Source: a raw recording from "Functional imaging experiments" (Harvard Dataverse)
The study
27 tethered flies, each expressing GCaMP6s and tdTomato in one mushroom body output neuron type (MBON03, MBON04 or MBON22), were imaged by two-photon microscopy in five 5-min trials: alone, before, during, and 1 h and 2 h after a second fly entered the arena. Single- and group-housed flies were included (housing inferred from file labels).

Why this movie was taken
It is the first, control trial of one group-housed adult female, head-fixed on an air-supported ball, alone, 10 min after mounting. No timed stimulus; walking is not shown. MBON03 (MBON-beta'2mp) neurites are seen in a single plane, orientation unknown. Three panels show one field: top, GCaMP6s (green, calcium); middle, GCaMP6s dF/F, black (0 or less) through purple and orange to pale yellow (3 or more), F0 being each pixel's 20th percentile, dim pixels damped; bottom, tdTomato (magenta, calcium-insensitive). 300 frames, 1.00 s apart, 0 to 300.6 s, each the mean of 8 raw frames; 0.311 µm/pixel. Rigidly aligned on tdTomato and smoothed, with edges filled by reflection; focal drift, deformation and bleaching are uncorrected. The authors excluded the first minute because scanning onset appeared to affect fluorescence.

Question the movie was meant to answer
Does GCaMP6s signal in MBON03 neurites change over time in a fly alone, and if so where, and is any change independent of tdTomato?

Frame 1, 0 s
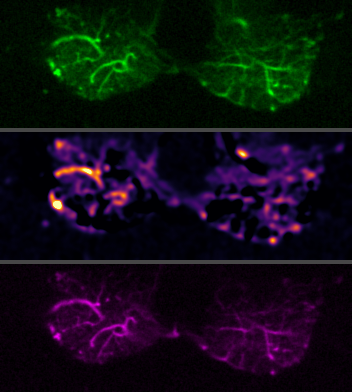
MBON03 is a glutamatergic mushroom body output neuron, one per hemisphere. From other work, each cell's dendrites fill the β'2mp zone of the lobe opposite its cell body, so its neurite crosses the midline [PMC4273437]; the dendrites sum Kenyon cell input, and the outputs lie outside the lobes in the crepine and superior medial protocerebrum [PMC4416108]. Dopamine neurons adjust the Kenyon cell synapses with experience and internal state. Odour-evoked or spontaneous drive should open calcium channels and brighten GCaMP6s, while tdTomato should stay constant. This trial asks how much calcium fluctuates in a solitary fly, before any social contact.

The plane cuts two arbors, one on each side of the midline, with thick branches giving way to fine twigs and swellings; thin neurites reach across between them. Compact arbors flanking the midline fit dendrites in the two lobe tips, although one plane cannot separate dendrite from axon.

GCaMP6s already sits above its low baseline along one arbor's arching branch, in swellings at its lateral edge and, more weakly, through the other arbor. This is not yet evidence of firing: tdTomato outlines most of the same branches, and raised signal beside dark gaps is what neurites lying at a different position or depth than later would produce. A short segment high in the other arbor is bright in GCaMP6s with little tdTomato. It could hold raised calcium, but a reporter imbalance or autofluorescence would look the same, and scanning onset could contribute.

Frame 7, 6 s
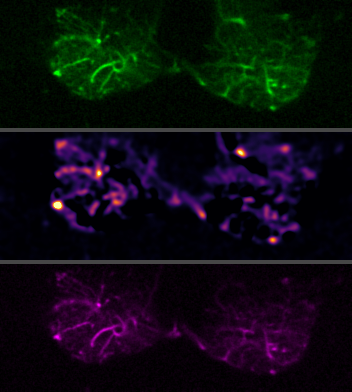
MBON03's GCaMP6s signal changes in both hemispheres at once here, probably because scanning has just begun. Relative to tdTomato it rises about a tenth in the first second, then falls about a tenth on both sides by 6 s. Two later trials of this fly open in the same way, so a photochemical effect of the laser, or a response of the fly to its light, is likelier than spontaneous drive.

The arbors also shift through the imaging plane. The arching branch fades in GCaMP6s, mostly within the first 3 s, but tdTomato fades along the same stretch. As it goes, a bright point at the branch's inner end and a straighter neurite below it sharpen in both reporters, as does the strand leading from the midline into the other arbor. Calcium cannot change tdTomato, so different stretches of neurite are probably entering and leaving focus as the brain settles, by slow tissue relaxation or movement of the fly.

The GCaMP6s-rich segment high in the other arbor stays bright with little tdTomato. In other neurons a brief GCaMP6s transient largely decays within a few seconds, so a single burst there is unlikely. Sustained calcium remains possible, as does a neurite with more GCaMP6s than tdTomato.

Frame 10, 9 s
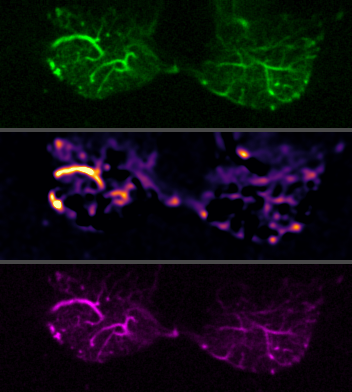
MBON03's arbors jump back close to their starting depth, probably because the fly moved and displaced its brain. The arching branch that had faded returns within about a second, between 7 and 8 s, then holds to 9 s. Its GCaMP6s and tdTomato brighten together along the same length, so a calcium rise is not needed to explain it. The straight neurite below it vanishes as long branches sharpen in the opposite arbor, and the strand leading there from the midline weakens, again in both reporters. The branch's very high dF/F is what a thick neurite would give at a spot where its baseline came from times it was out of focus.

The return allows a comparison at nearly one depth. In the twigs of both arbors, GCaMP6s at 9 s is about 10 to 15% lower than at 0 s, while tdTomato is almost unchanged. The opening decline is therefore real and not positional, and scanning onset remains its likeliest cause.

The fast reversal weakens my earlier suggestion of slow tissue relaxation; a muscle contraction or postural shift fits better. The GCaMP6s-rich segment high in the other arbor blurs and dims during the same shift, so its dimming cannot be read as falling calcium.

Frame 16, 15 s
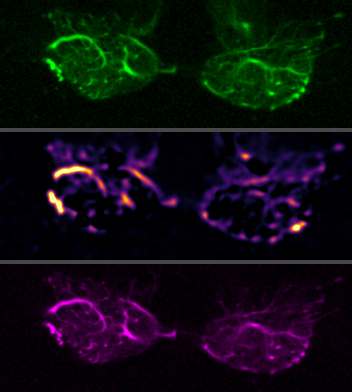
MBON03 shows no large calcium transient while its arbors hold nearly still from 9 to 12 s. GCaMP6s and tdTomato keep almost the same pattern, and the opening decline has levelled off. At 11 s the twigs of the arching-branch arbor brighten about a tenth in GCaMP6s with tdTomato nearly steady, and the other arbor follows only weakly; this could be a small calcium rise, but a single step of this size is uncertain.

The arbors then begin to shift at 13 s and change plane abruptly by 14 s. The forked branch medial to the arching one gives way to a thick curved segment, and a neurite along that arbor's medial border sharpens. Across the midline, an arched branch and a row of lateral swellings come up as the linking strand fades. tdTomato follows all these changes, including where dF/F rises in the border neurite and swellings, so displacement explains them without added calcium. Stillness followed by a jump again suggests intermittent fly movement.

The GCaMP6s-rich, tdTomato-poor segment persists through the jump, slightly displaced. That steadiness favours a fixed difference in reporter content, or green autofluorescence, over a burst, though sustained calcium remains possible.

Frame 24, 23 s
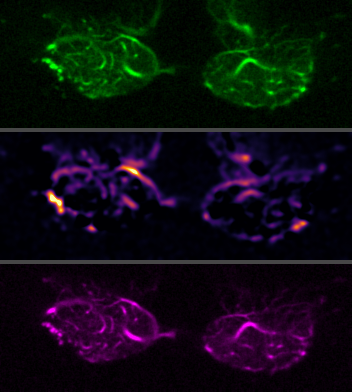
MBON03 gives at most a small calcium change here, because its arbors rock between two nearby depths. From 15 to 16 s the arching branch dims, while the medial border neurite strengthens and, across the midline, the arched branch thickens into a sharp bend. The arbors hold that depth to 19 s, and within this pause GCaMP6s rises by under a tenth in the twigs of both arbors, peaking at 18 s, while tdTomato stays steady. A weak shared calcium rise could do this.

At 20 s most of the displacement reverses towards the 15 s pattern, and by 22 to 23 s the neurites are back at the other depth, with the arching branch fainter still. tdTomato follows each swing, so the larger dF/F changes need no calcium rise. Return to a repeated position suggests elastic displacement of the brain, probably by muscle contraction.

The GCaMP6s-rich, tdTomato-poor segment lengthens into an oblique streak by 23 s, but is compact again at 20 s, when the arbors swing back. This depth dependence favours a fixed GCaMP6s-rich or autofluorescent structure over a burst, without excluding sustained calcium.

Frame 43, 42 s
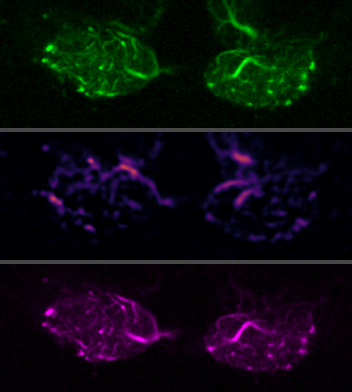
MBON03 gives its first candidate calcium change on one side. From 23 to 37 s the neurites stay near one depth, apart from slight rocking near 27 s. In the arbor with the sharp bend, GCaMP6s sinks about a tenth by 26 s and then climbs about a fifth from 27 to 32 s, while tdTomato falls slightly. The opposite arbor hardly changes over that rise. One neuron has probably received extra drive, perhaps from the Kenyon cells of its own lobe, although slight tilt and the recent start of scanning make this tentative.

The arbors then change depth in two steps, at 38 and 42 s, as postural shifts might produce. GCaMP6s dims in the lateral swellings and along part of the medial border neurite, while fine twigs and varicosities sharpen along the arbor's lower rim. Across the midline, the bent branch lengthens toward the inner edge. tdTomato broadly follows, so the dF/F decline there needs no fall in calcium.

The GCaMP6s-rich segment now opens into a forked, thick process with only faint tdTomato. This suggests a neurite with unequal reporter content, rather than an isolated autofluorescent spot, although a branching trachea or sustained calcium is not excluded.

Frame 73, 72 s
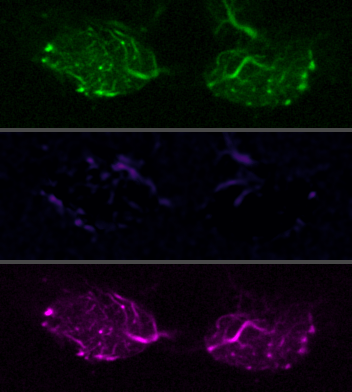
MBON03's calcium now fluctuates in both hemispheres largely together. The arbors stay near one depth, with thick branches holding their positions and tdTomato almost constant. GCaMP6s nevertheless rises about a tenth to a peak near 44 s, falls by 52 s, reaches a low on both sides at 60 to 61 s, recovers by about a fifth at 64 s, then sinks again. By 72 s the arbor with the bent branch is at its lowest so far, while the opposite arbor is only about as low as at 61 s. A smaller rise near 57 s is confined to that opposite arbor. The recoveries argue against bleaching alone, and the stable tdTomato argues against a general laser change. Kenyon cells of each lobe mainly serve their own side, so a shared swing probably comes from dopamine neurons, which innervate both lobes [PMC4273437], or from a brain-wide change of state. A GCaMP6s-channel detection change is not excluded.

The forked process does not keep time with the arbors: it brightens as they fall to their 61 s low and dims as they recover at 64 s. This weakens its link to arbor calcium.

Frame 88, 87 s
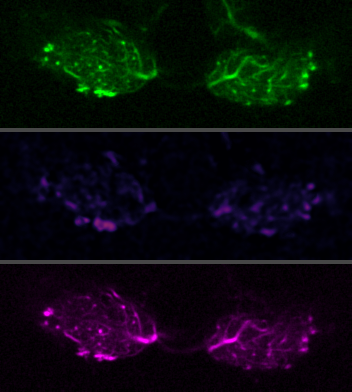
MBON03 now shows its clearest calcium rise so far, in both hemispheres together. Its GCaMP6s first sinks to the lowest level yet, at about 75 to 77 s, and lies low again at 84 s. Between 84 and 87 s it then climbs through most branches, fine twigs and varicosities, by about a quarter in one arbor and over a third in the arbor with the bent branch, while tdTomato changes by about 5%. The best comparison is 82 s, when the same neurites, and the thin strand joining the arbors across the midline, lay in focus; tdTomato looks nearly the same then, yet only at 87 s is dF/F raised throughout. Dopamine neurons reaching both lobes, or a brain-wide arousal change, could probably depolarise both neurons at once; a gain change in the GCaMP6s channel is not excluded.

Movement explains more of the earlier change. Around 77 to 80 s the arbors shift depth, bringing the joining strand into focus in both reporters, and they rock partly back at 84 s. The lower-rim varicosities were already raised at 80 s, so their high dF/F is partly positional. The forked process is below its own baseline, so dF/F hides a brightening of about 30% from 85 to 87 s; its faint tdTomato-channel signal grows in proportion, so focus and calcium cannot be separated there.

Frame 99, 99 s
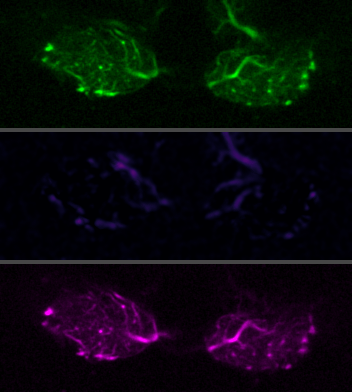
MBON03's bilateral calcium rise now appears to subside: both arbors keep a raised, diffuse GCaMP6s signal until about 92 s, then lose most of it by 97 to 99 s. Movement alone explains this poorly. The arbors lie at a similar depth at 91 and 99 s, with the bent branch extended and tdTomato in the thick branches nearly unchanged, yet the fine twigs show raised dF/F only at the earlier time. A fall over several seconds, slower than GCaMP6s usually decays after a brief burst, suggests that shared drive to the two neurons wanes gradually, although slight blurring of twigs and a GCaMP6s-channel change could contribute.

Depth still governs the thick neurites. Between 89 and 91 s the joining strand fades in both reporters while the forked process and the upper branches rise in dF/F. The forked process stays raised at 97 s as the twigs fall, which further weakens its link to arbor calcium.

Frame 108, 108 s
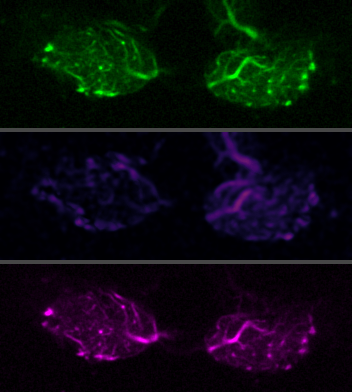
MBON03's two neurons first rise together, then one rises nearly alone. From 100 to 102 s GCaMP6s climbs about a fifth in both arbors with tdTomato and depth steady, and it eases slightly by 105 s, so a shared drive probably came and began to wane. In the arbor with the bent branch it then climbs again, spreads through thick branches, twigs and varicosities by 107 s and peaks at 108 s, about 20% above 105 s. The opposite arbor gains only about 5%, and tdTomato in both keeps nearly the same pattern and brightness. A gain change in the GCaMP6s channel should have affected both sides, and a depth shift should have altered tdTomato, so one neuron has probably received stronger drive than its partner, perhaps from the Kenyon cells of its own lobe. A small local tilt cannot be fully excluded.

The forked process brightens too, abruptly at 108 s. Its tdTomato is too faint to separate calcium from focus, and it barely brightened during the shared rise at 102 s, so its membership of the active cell stays open.

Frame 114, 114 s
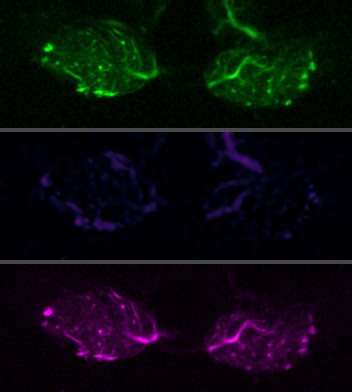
MBON03's one-sided calcium rise is ending: in the arbor with the bent branch, diffuse dF/F among twigs and varicosities stays high at 109 s, drops clearly by 110 s and is close to baseline by 112 s. tdTomato keeps nearly the same pattern throughout, and the opposite arbor's twigs decline only slightly. A fall over about three seconds fits GCaMP6s recovery as calcium is pumped out after extra drive to this neuron stops. It strengthens the case for a real, largely one-sided transient.

The thick branches follow a different course. They stay raised in dF/F until 113 s, while upper branches across the midline strengthen, then both fade abruptly by 114 s as the opposite arbor's lower rim rises. A small depth shift probably causes this step. The forked process dims at 110 s but brightens again at 112 to 113 s as the twigs fall, so it does not simply report the active cell's calcium; focus probably explains part of its signal.

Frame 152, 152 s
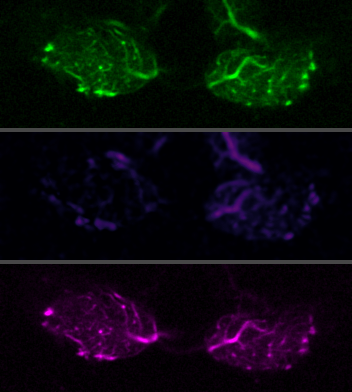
MBON03's two neurons mix shared and separate calcium changes. GCaMP6s first rises in both arbors at 116 to 118 s, persists around the bent branch to 120 s while the opposite arbor falls back, then jumps in the opposite arbor at 122 s as the bent-branch side declines. The lead thus passes from one neuron to the other within about two seconds, with tdTomato and depth steady. Both sink to a low by about 128 s, rise together by about a third at 137 to 139 s, the opposite arbor slightly earlier, and fall again by 146 s. By 152 s the bent-branch arbor has risen by about a fifth, its partner only slightly. Depth changes are a poor explanation, and a GCaMP6s gain change cannot switch sides. Each neuron probably receives some drive of its own, as from the Kenyon cells of its own lobe, on top of drive reaching both; no cue was given here.

The forked process is bright at 120 and 152 s with the bent-branch arbor, but it stays bright at 122 s as that arbor declines, is raised at 133 s when those twigs are low, and is only weakly raised at 139 s. It cannot stand for that neuron's calcium.

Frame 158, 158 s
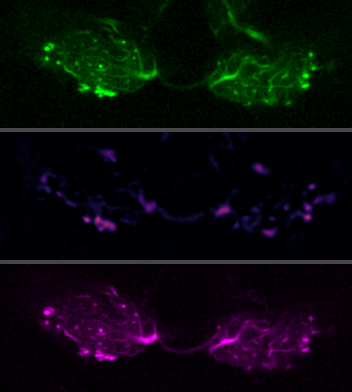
MBON03's calcium rise, stronger on the bent-branch side, ends here, and a movement of the brain follows it. In that arbor, twigs and thick branches keep a raised, diffuse GCaMP6s dF/F until 154 s, drop sharply by 155 s and lie near baseline by 156 to 157 s. tdTomato changes little over this fall. The opposite arbor does not drop at 155 s; it declines about half as much, a second later. Extra drive to one neuron has therefore probably stopped, letting calcium be cleared within a few seconds, as at 109 to 112 s, while any shared drive wanes too. The forked process fades along most of its length in the same second, but its lower end stays raised; with so little tdTomato there, a slight focal shift cannot be told from falling calcium.

By 158 s the arbors change depth: the strand joining them sharpens and the bend of the branch fades, in both reporters. The high dF/F now appearing in lateral swellings and lower-rim varicosities on both sides is thus largely positional, not a new bilateral calcium rise.

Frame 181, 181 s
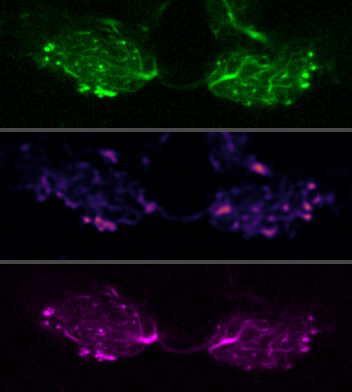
MBON03's two neurons raise calcium together by 181 s, in the strongest bilateral rise so far. The arbors stay close to their 158 s depth, and tdTomato changes by only about 3%, yet from 177 to 181 s GCaMP6s climbs by about a third in one arbor and two fifths in the arbor with the bent branch, through twigs and varicosities. Weaker bilateral rises near 159, 166 and 173 s are separated by lows, the deepest at 168 and 177 s, so shared drive probably waxes and wanes over several seconds, through dopamine neurons reaching both lobes or changing arousal. The joining strand does not exceed its 158 s dF/F, which argues weakly against a GCaMP6s-channel gain change.

The forked process is nearly dark at 166 s while the twigs are raised, then brightens by 177 s as they fall, and peaks with them at 181 s. Calcium may contribute to that peak, but the mismatch again points to slight focal drift or separate control. The lateral swellings and lower-rim varicosities stay raised even at the lows, which supports a positional component there.

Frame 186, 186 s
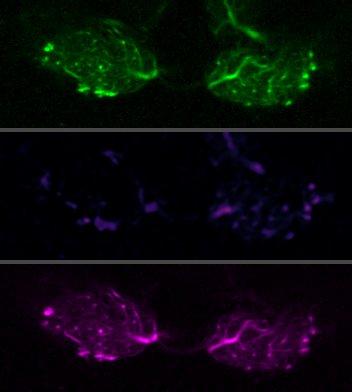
MBON03's bilateral calcium rise subsides here, first on one side. From 181 to 184 s, with tdTomato nearly unchanged and the arbors close to one depth, GCaMP6s dF/F falls step by step in both arbors. The twigs opposite the bent branch are near baseline by 184 to 185 s, while those around the bent branch still hold a weak signal at 186 s. Shared drive has probably waned as calcium is cleared, with the bent-branch neuron starting higher or receiving some drive for longer. A GCaMP6s-channel change could add to the common fall.

The lateral swellings, lower-rim varicosities and forked process also dim before the depth changes. Calcium therefore probably contributes to their dF/F on top of position, and the forked process follows the arbor here, unlike at 166 to 177 s.

Around 185 s a small depth shift follows: the joining strand fades in both reporters and the bent branch extends, so the last of the decline is partly positional.

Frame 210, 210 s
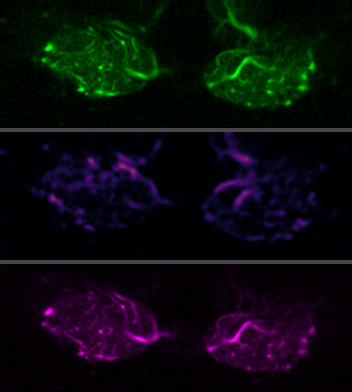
MBON03's neurons again raise calcium both separately and together. At 190 s GCaMP6s jumps about 13% through the twigs of the arbor opposite the bent branch, while the bent-branch arbor barely rises and tdTomato hardly changes; by 192 s the jump is gone. This reverses the usual asymmetry, so each neuron probably receives some drive of its own. Both arbors reach a low at 196 to 199 s, then rise together by 206 s by nearly half. The brain rocks repeatedly during this climb, so the joining strand flickers in both reporters, but tdTomato gains only about 5%. Displacement can therefore explain only a small part, and dopamine neurons reaching both lobes or arousal could drive the rest; a GCaMP6s-channel change could contribute.

The forked process stays faint at 206 s despite the bilateral rise, so its signal cannot stand in for arbor calcium.

By 208 s the twigs of the bent-branch arbor have fallen back, while the opposite arbor stays raised. At 210 s the brain has changed depth: the joining strand disappears and arched branches sharpen in both reporters. Their high dF/F is largely positional, but the twigs, the opposite arbor's most clearly, remain brighter than at other times the arbors lay at this depth, so raised calcium probably persists.

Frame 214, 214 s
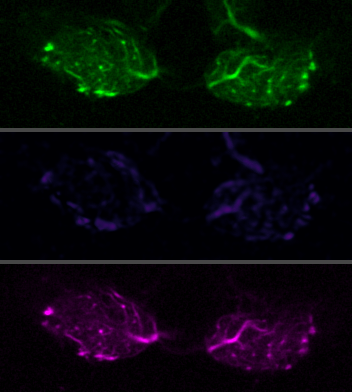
MBON03's calcium rise ends here, last in the arbor opposite the bent branch, as the arbors return towards their earlier depth. That arbor stays raised to 211 s, then falls by about 15% through 214 s, while tdTomato changes by only about 2%. The bent-branch arbor, already much reduced, shows little further change in its twigs. Shared drive has therefore probably waned, with calcium cleared later in one neuron than in its partner, although residual drift could add to the decline.

The brain shifts within a second: by 212 s the arched branches fade and the joining strand starts to reappear in both reporters. Most of the abrupt dF/F loss in those branches is therefore positional, as is the gain in the lower rim opposite the bent branch. The quick return fits another brief fly movement and elastic recoil.

The forked process loses its side branch and dims, which the depth shift can explain.

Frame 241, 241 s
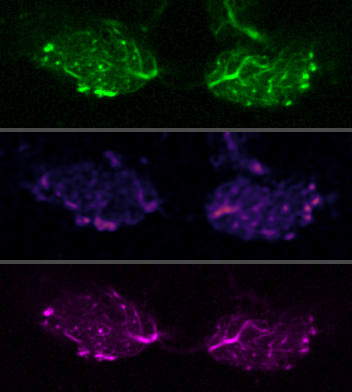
MBON03's two neurons raise calcium together by 241 s, more strongly in the arbor with the bent branch, after a smaller shared fluctuation. From 227 s the arbors stay close to one depth and tdTomato barely changes. Diffuse GCaMP6s rises by roughly a quarter in both arbors by 230 to 231 s, sinks to baseline in most twigs by 236 s, then climbs throughout both arbors by about 40% at 241 s. Dopamine neurons reaching both lobes or changing arousal probably drive these swings, with somewhat more drive to the bent-branch neuron. The joining strand does not brighten at 241 s although tdTomato still shows it, which argues weakly against a GCaMP6s-channel gain change.

The earlier rise at 221 to 223 s is slight in the twigs, about 5%, and less secure: the joining strand fades in both reporters as rim branches gain dF/F, so depth contributes. Lateral swellings, lower-rim varicosities and the base of the bent branch stay raised even at the lows, a positional offset on which the 241 s rise is added. The forked process brightens at 241 s with both arbors, which allows some calcium contribution but does not tie it to one neuron.

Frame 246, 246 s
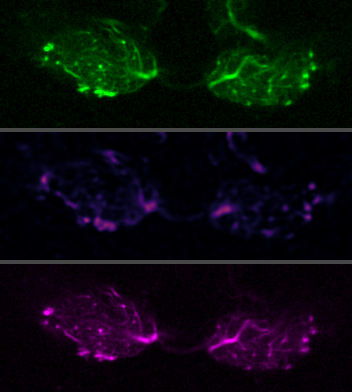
MBON03's bilateral calcium rise subsides, and this time the bent-branch neuron starts to fall first. Its twigs peak at about 242 s, decline through 243 and 244 s, and are near baseline by 245 to 246 s. The opposite arbor holds its weaker GCaMP6s dF/F until 244 s, then falls. tdTomato keeps nearly the same pattern, so drive has probably waned and calcium is being cleared over a few seconds. The staggered fall, in the reverse order to that at 181 to 186 s, suggests that each neuron's drive ends partly on its own.

The joining strand instead gains dF/F from 243 to 245 s as the twigs dim, which a falling GCaMP6s-channel gain could not produce. tdTomato sharpens slightly there too, so a small depth shift is likely, although a delayed calcium rise in this neurite is possible. The forked process dims with its neighbouring arbor, but its stem sharpens again at 246 s, probably through focus. The swellings and branch bases stay raised, consistent with their positional offset.

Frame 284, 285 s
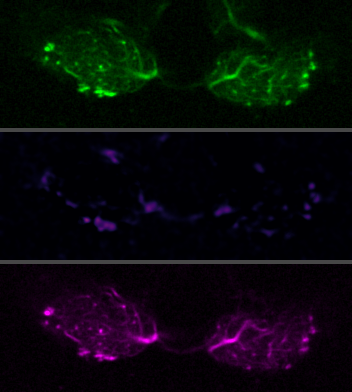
MBON03's two neurons keep fluctuating, with the lead passing from one side to the other, while the brain moves only at intervals. GCaMP6s is modestly raised on both sides near 250 s, with depth contributing, and the opposite arbor then stays slightly higher to 257 s. The bent-branch arbor rises by about a quarter to a peak at 263 s while its partner gains little, and both are low by 272 s. Both then jump by 274 s, by about two fifths around the bent branch and a quarter opposite, and the opposite arbor climbs further to a peak at 277 s as the bent-branch side eases. A GCaMP6s-channel gain change cannot reverse the asymmetry, and bleaching cannot produce the rises. Each neuron therefore probably receives some drive of its own on top of stronger shared drive.

At 278 s the brain makes its largest jump since the first minute: the joining strand flashes into focus for about a second and fades by 279 s, in both reporters. The raised swellings in that second are positional. The twig rise came before the jump and fades by 280 s; a brief one on the bent-branch side follows at 282 s, and both arbors are low at 285 s.

The forked process brightens with both arbors at 274 to 277 s and drops at the jump, so it does not single out the bent-branch neuron. The joining strand persists at 271 s while most twigs are dark, consistent with a mainly positional signal.

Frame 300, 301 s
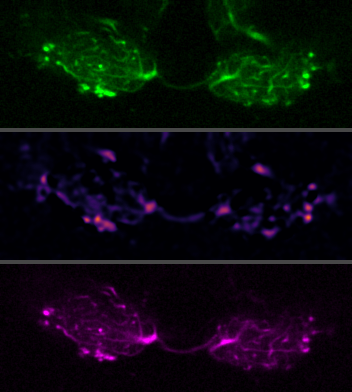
MBON03 gives one last clear calcium rise, in both hemispheres but stronger and earlier in the bent-branch arbor. Diffuse GCaMP6s dF/F appears in that arbor's twigs by 288 s; by 290 s it has gained about a quarter and the opposite arbor nearly a fifth. tdTomato changes by only about 2%, despite a slight shift at 288 s, so shared drive with some extra to the bent-branch neuron is the likeliest cause. The forked process brightens strongly from 287 to 290 s, but as the depth also changes slightly and its tdTomato is so faint, this does not settle which cell, if any, it belongs to.

By 293 s a depth shift sharpens the joining strand and a long transverse neurite and shortens the bent branch in both reporters, so the higher dF/F there and in the lateral swellings is largely positional. At the new depth, the diffuse twig signal wanes by 296 to 298 s with tdTomato steady, probably as calcium is cleared.

Swellings and the forked process's lower end brighten on both sides at 301 s, perhaps a new shared rise, but recording ends. Overall, MBON03 calcium fluctuates in a solitary fly, mostly on both sides together and partly independently.

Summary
MBON03, one glutamatergic neuron per hemisphere, is known to sum Kenyon cell input in the β'2 zone of the lobe opposite its cell body [PMC4273437], with synaptic strength adjusted by dopamine. Here both arbors changed in three ways. First, GCaMP6s rose for a second and then fell over about 10 s on both sides, as at the start of two later trials of this fly, so scanning onset is the likely cause. Second, displacement moved branches through focus in GCaMP6s and tdTomato together, mostly in the first minute, with jumps at 8, 14, 16, 20, 38 and 42 s, and again at 114, 158, 210 and 278 s and by rocking near 196–206 s. Third, while tdTomato kept nearly the same level, GCaMP6s rose diffusely through twigs by about 20–50% for several seconds and fell back. Most of these rises were shared: near 44, 64, 88, 102, 138, 181, 206, 230, 242, 275 and 290 s. The left and right GCaMP6s/tdTomato ratios were strongly correlated (r about 0.8). Smaller differences rode on top: the bent-branch neuron led at 108, 120, 153 and 263 s, the opposite one at 122, 190 and 277 s. Drive reaching both lobes, as from dopamine neurons that innervate both, or arousal, plus separate Kenyon cell input to each cell, probably produces this mixture. The ratio also crept up by about a fifth between 60–100 s and the last 40 s, as GCaMP6s gained about 10% and tdTomato lost slightly less; drift and unequal bleaching could contribute.

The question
Yes, with limits. GCaMP6s does change over time in a fly alone, in the twigs and varicosities of both arbors, and largely independently of tdTomato: changes in the tdTomato pattern accounted for less than a tenth of the ratio's variation after 78 s. The best evidence is the bilateral rises at 177–181 and 236–242 s, the largely one-sided rise and fall at 105–112 s, and the switch of sides at 120–122 s, all with nearly stable tdTomato. A gain change cannot explain the side differences, but could add to the shared swings. Changes in thick branches, swellings and the joining strand are largely positional: 42 and 210 s show nearly the same depth and the same raised branches. Single-plane imaging, local tilt and the absence of walking data leave amplitude and cause unresolved.

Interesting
1. The two MBON03s fluctuate mostly together, with smaller independent swings. Kenyon cell odour responses in larvae are almost entirely ipsilateral while dopaminergic and other modulatory inputs respond on both sides [PMC13537232], so the shared part could come from dopamine or arousal and the separate part from each lobe's Kenyon cells. Two other trials of this fly show the same correlation (about 0.65–0.7). Confidence is good for the correlation, low for its cause. Volumetric imaging with tdTomato-normalised left and right traces, walking recorded, and dopamine neurons silenced would test it.

2. The forked process is rich in GCaMP6s but has only about a tenth of the thick branches' relative tdTomato signal, and that residue rises and falls in proportion to GCaMP6s, as channel crosstalk would. tdTomato therefore cannot show whether its changes are focus or calcium. It follows the two arbors about equally and weakly, and not the difference between them, so nothing ties it to the bent-branch neuron. It could be an autofluorescent trachea, or another cell labelled by only one reporter: from other work, one MBON03 driver also labels other output neurons with some reporter insertions [PMC4273437], although the driver used here is unknown. A z-stack, single-cell labelling and imaging of flies without GCaMP6s would separate these.

3. Some rises are followed within seconds by brain displacement (about 114, 158 and 278 s), which could suggest that calcium anticipates movement. Across the trial, however, displacement showed no consistent lead or lag to calcium, so this may be chance. Displacement is also a poor stand-in for behaviour. Aligning calcium to ball and body video across flies would test it.

